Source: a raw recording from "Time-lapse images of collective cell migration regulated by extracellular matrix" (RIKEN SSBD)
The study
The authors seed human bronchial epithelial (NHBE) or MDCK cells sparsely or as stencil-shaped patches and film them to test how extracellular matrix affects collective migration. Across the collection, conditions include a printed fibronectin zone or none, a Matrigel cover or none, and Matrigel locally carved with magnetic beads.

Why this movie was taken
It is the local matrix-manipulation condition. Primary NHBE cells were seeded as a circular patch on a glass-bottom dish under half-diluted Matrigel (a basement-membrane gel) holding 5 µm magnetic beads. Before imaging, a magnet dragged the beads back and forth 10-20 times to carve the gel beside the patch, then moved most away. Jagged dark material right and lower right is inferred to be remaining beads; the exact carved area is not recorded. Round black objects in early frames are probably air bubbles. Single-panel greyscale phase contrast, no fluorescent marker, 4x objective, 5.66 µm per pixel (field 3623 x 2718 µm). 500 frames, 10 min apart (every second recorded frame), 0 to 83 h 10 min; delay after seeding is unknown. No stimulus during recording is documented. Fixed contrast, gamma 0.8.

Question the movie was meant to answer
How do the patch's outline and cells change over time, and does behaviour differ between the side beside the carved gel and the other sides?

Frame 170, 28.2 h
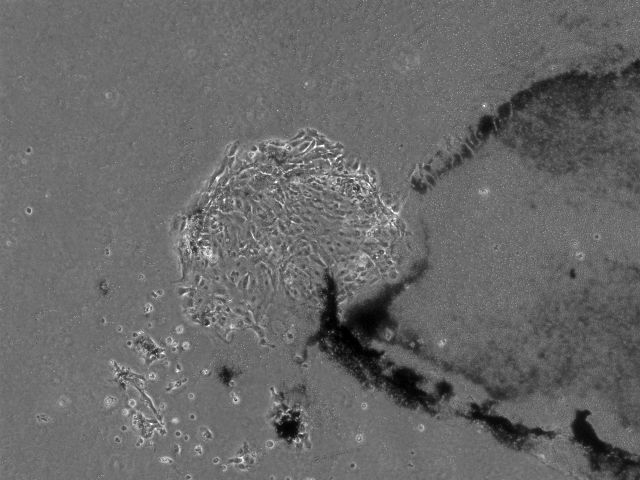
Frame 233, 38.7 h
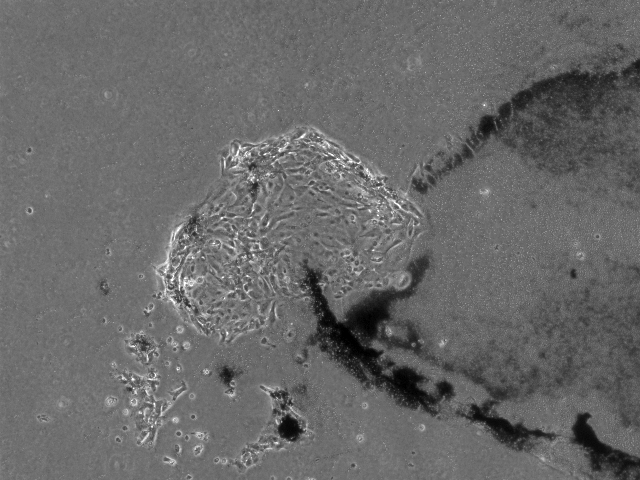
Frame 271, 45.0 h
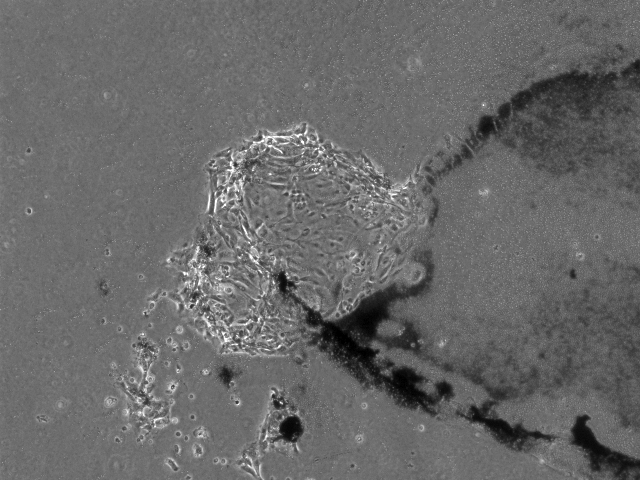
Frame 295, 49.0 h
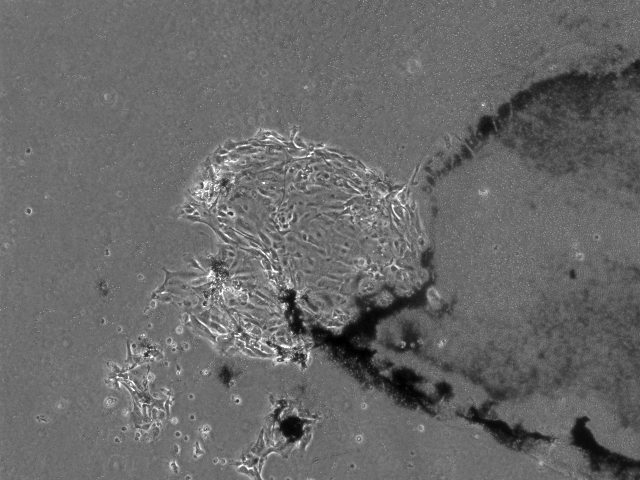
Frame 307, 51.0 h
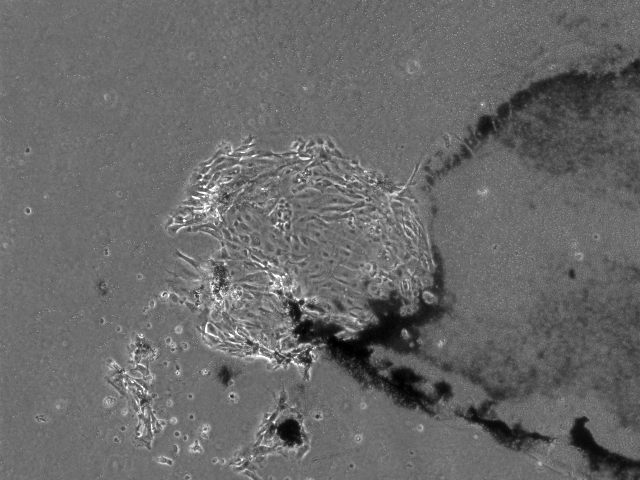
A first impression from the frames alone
One small site acts as a long-lived pin for the whole rim. Seen: bright streaks converge at this rim corner at about 21-28 h. From 47.5 h a thin straight strand runs from nearly the same place toward the striped bead line. It is clear through about 68 h and a short remnant remains near the end. Rim cells fan out from this node while the sheet streams, turns and reverses around it; other corners peak and collapse within hours. Inference: one matrix attachment, perhaps a gel fold or fibre bundle pulled taut, holds the collective for a day or more and marks the hinge between the old rim and the new lobe. The notes mention renewed grip here but not this strand or how long it lasts. It could be a passive gel crease that cells happen to abut.

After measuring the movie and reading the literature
A gel crease marks, not pins, the rim
In this one film, the strand beside the cell patch forms at a feature of the gel that was there before the cells reached it; its tip abruptly changed shape once as the cells arrived at about 40–41 hours, and the patch edge kept moving back and forth along it rather than staying held in one place.

Two tests that the pin idea needs cannot be run: cutting the strand, and repeating it in another movie. All that follows is one strand in one movie.

A patch of human airway cells lies under Matrigel beside a line of magnetic beads. The first reader saw a strand from the rim to that line and proposed that one matrix attachment pins the rim for a day or more.

The strand is real. Its upper core stays within 6–8 µm at two rows, 21 µm at a third, from frame 292 to the end, fading after about frame 425. Bright curved creases line the beads in the first frame, with no cells on them, and a ridge at row 178 lies ahead of the cells. I infer a gel crease or edge. Against a simple continuous object, the tip matches its later shape poorly in the first 10 h (0.31–0.41), so it was reshaped while the rim approached, and the lower segment could be a cell-made track.

As the rim arrives at 40.3–40.8 h the tip changes abruptly; a second burst comes at about 77 h. The first shift is roughly 43 µm toward the patch, by a poor match, while 4 of 4 bead stripes stay still. A brief pull is plausible; so is a crease springing open. Height or focus change of the fold could also mimic a shift.

It is not a long-lived pin of one node. In 12 of 12 detector settings the rim moves along the strand by at least 91 µm (frames 115–240) and 64 µm (frames 286–410). Cells near the node move at 11–17 µm/h. The strand does not sway with them, in a test that detects a 1.7 µm sway; a very stiff tether could also stay still.

The hinge is genuine but broad. In frames 285–500 the 40–70° rim barely moves (SD 14–28 µm) while 0–25° moves widely (SD 71–126 µm). Rim beside the node is also quiet, which the pin idea would predict, but strand-free rim at 145–155° is as still. Intact gel resisting and carved gel yielding, the source paper's conclusion from Fig. 6, is enough. In the text I read I found no crease or strand.

The nearest known result is back-and-forth organoid branches reshaping collagen, with tension proven by cutting; bulk Matrigel shows little plasticity. What is left as new is small: one local gel feature reshaped as a sheet arrives. Its cause and its load are untested.

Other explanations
1) A taut attachment holding the whole rim for a day or more. The decisive test, cutting the strand, cannot be run here. For: cells fan from the node, it sits at the hinge, nearby rim is quiet, and the tip changes as the rim arrives. Against: the rim slides at least 64–91 µm along it (12 of 12 settings), strand-free rim at 145–155° is as still, and the strand does not sway with the sheet; a very stiff tether could also not sway. A brief grip at 40–41 h is plausible. About 10%.

2) A tunnel edge, footprint or retraction fibre left when cells that advanced at 41–47 h withdrew. For: the double-edged strand with a hooked lower end shows on withdrawal (frames 284–310), the early tip shape matches poorly, and the source paper shows cell-made tunnels. Against: the upper ridge and row 178 feature precede cell contact. It may well explain the lower segment; as the sole cause about 20%.

3) Different structures replacing one another. True of the rim node (21–28 h corner versus later node) and possibly of the lower segment; the upper ridge stays at one place.

4) Processing. No averaging across movies and no projection was done by me. Every second recorded frame is kept, so a change within 10 min is unresolved, and 2D phase contrast cannot give depth: a shift of focus or height of a fold could look like sideways movement. Drift, splicing and general focus change are argued against by the still stripes and speck.

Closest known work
Nearest in mechanism: PMC8115695 (opened by passages). Mammary organoid branches move back and forth, pull on collagen I and remodel it plastically; cutting the collagen ahead makes the branch recoil. Same: back-and-forth collectives beside lastingly reshaped matrix. Differs: 3D collagen, tension proven. Left as new: only that one Matrigel feature, at the border of carved gel, changes shape as a flat sheet arrives (1 movie).

PMC8239002 (opened): same experiment; explains rim stillness by gel resistance and lobe advance by carving. No strand or crease found in the text I read.

PMC7612859 (opened by passages): bulk Matrigel is nearly linear with little plasticity, so the lasting change here may be unfolding or detachment of a crease.

PMC9915997 (opened by passages; preprint): stromal cells wrinkle a basement-membrane layer and migrate along the wrinkles. Differs: fibroblasts make them; here the creases precede contact.

PMC11717197 (opened by passages): aligned collagen fibres transmit force for epithelial cluster migration. Differs: aligned soft substrate, no single crease.

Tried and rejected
A first whole-patch mask leaked into bead regions in some frames; I replaced it with a noise-normalised one, whose 35° ray is still unreliable. Stripe-parallel test: stripe angles and coherences were inconsistent, so the idea of a wrinkle series was dropped. Fold registration first failed on a software argument, redone. Near-zero tip-to-rim distances at 40–41 h are fold motion, so rejected; the on-axis distances of 25–100 µm at 42–47 h depend on threshold and line (medians 23–137 µm), so I no longer quote a narrow value there. Step-by-step matching for continuity proved weak because plain gel also scores 0.95.

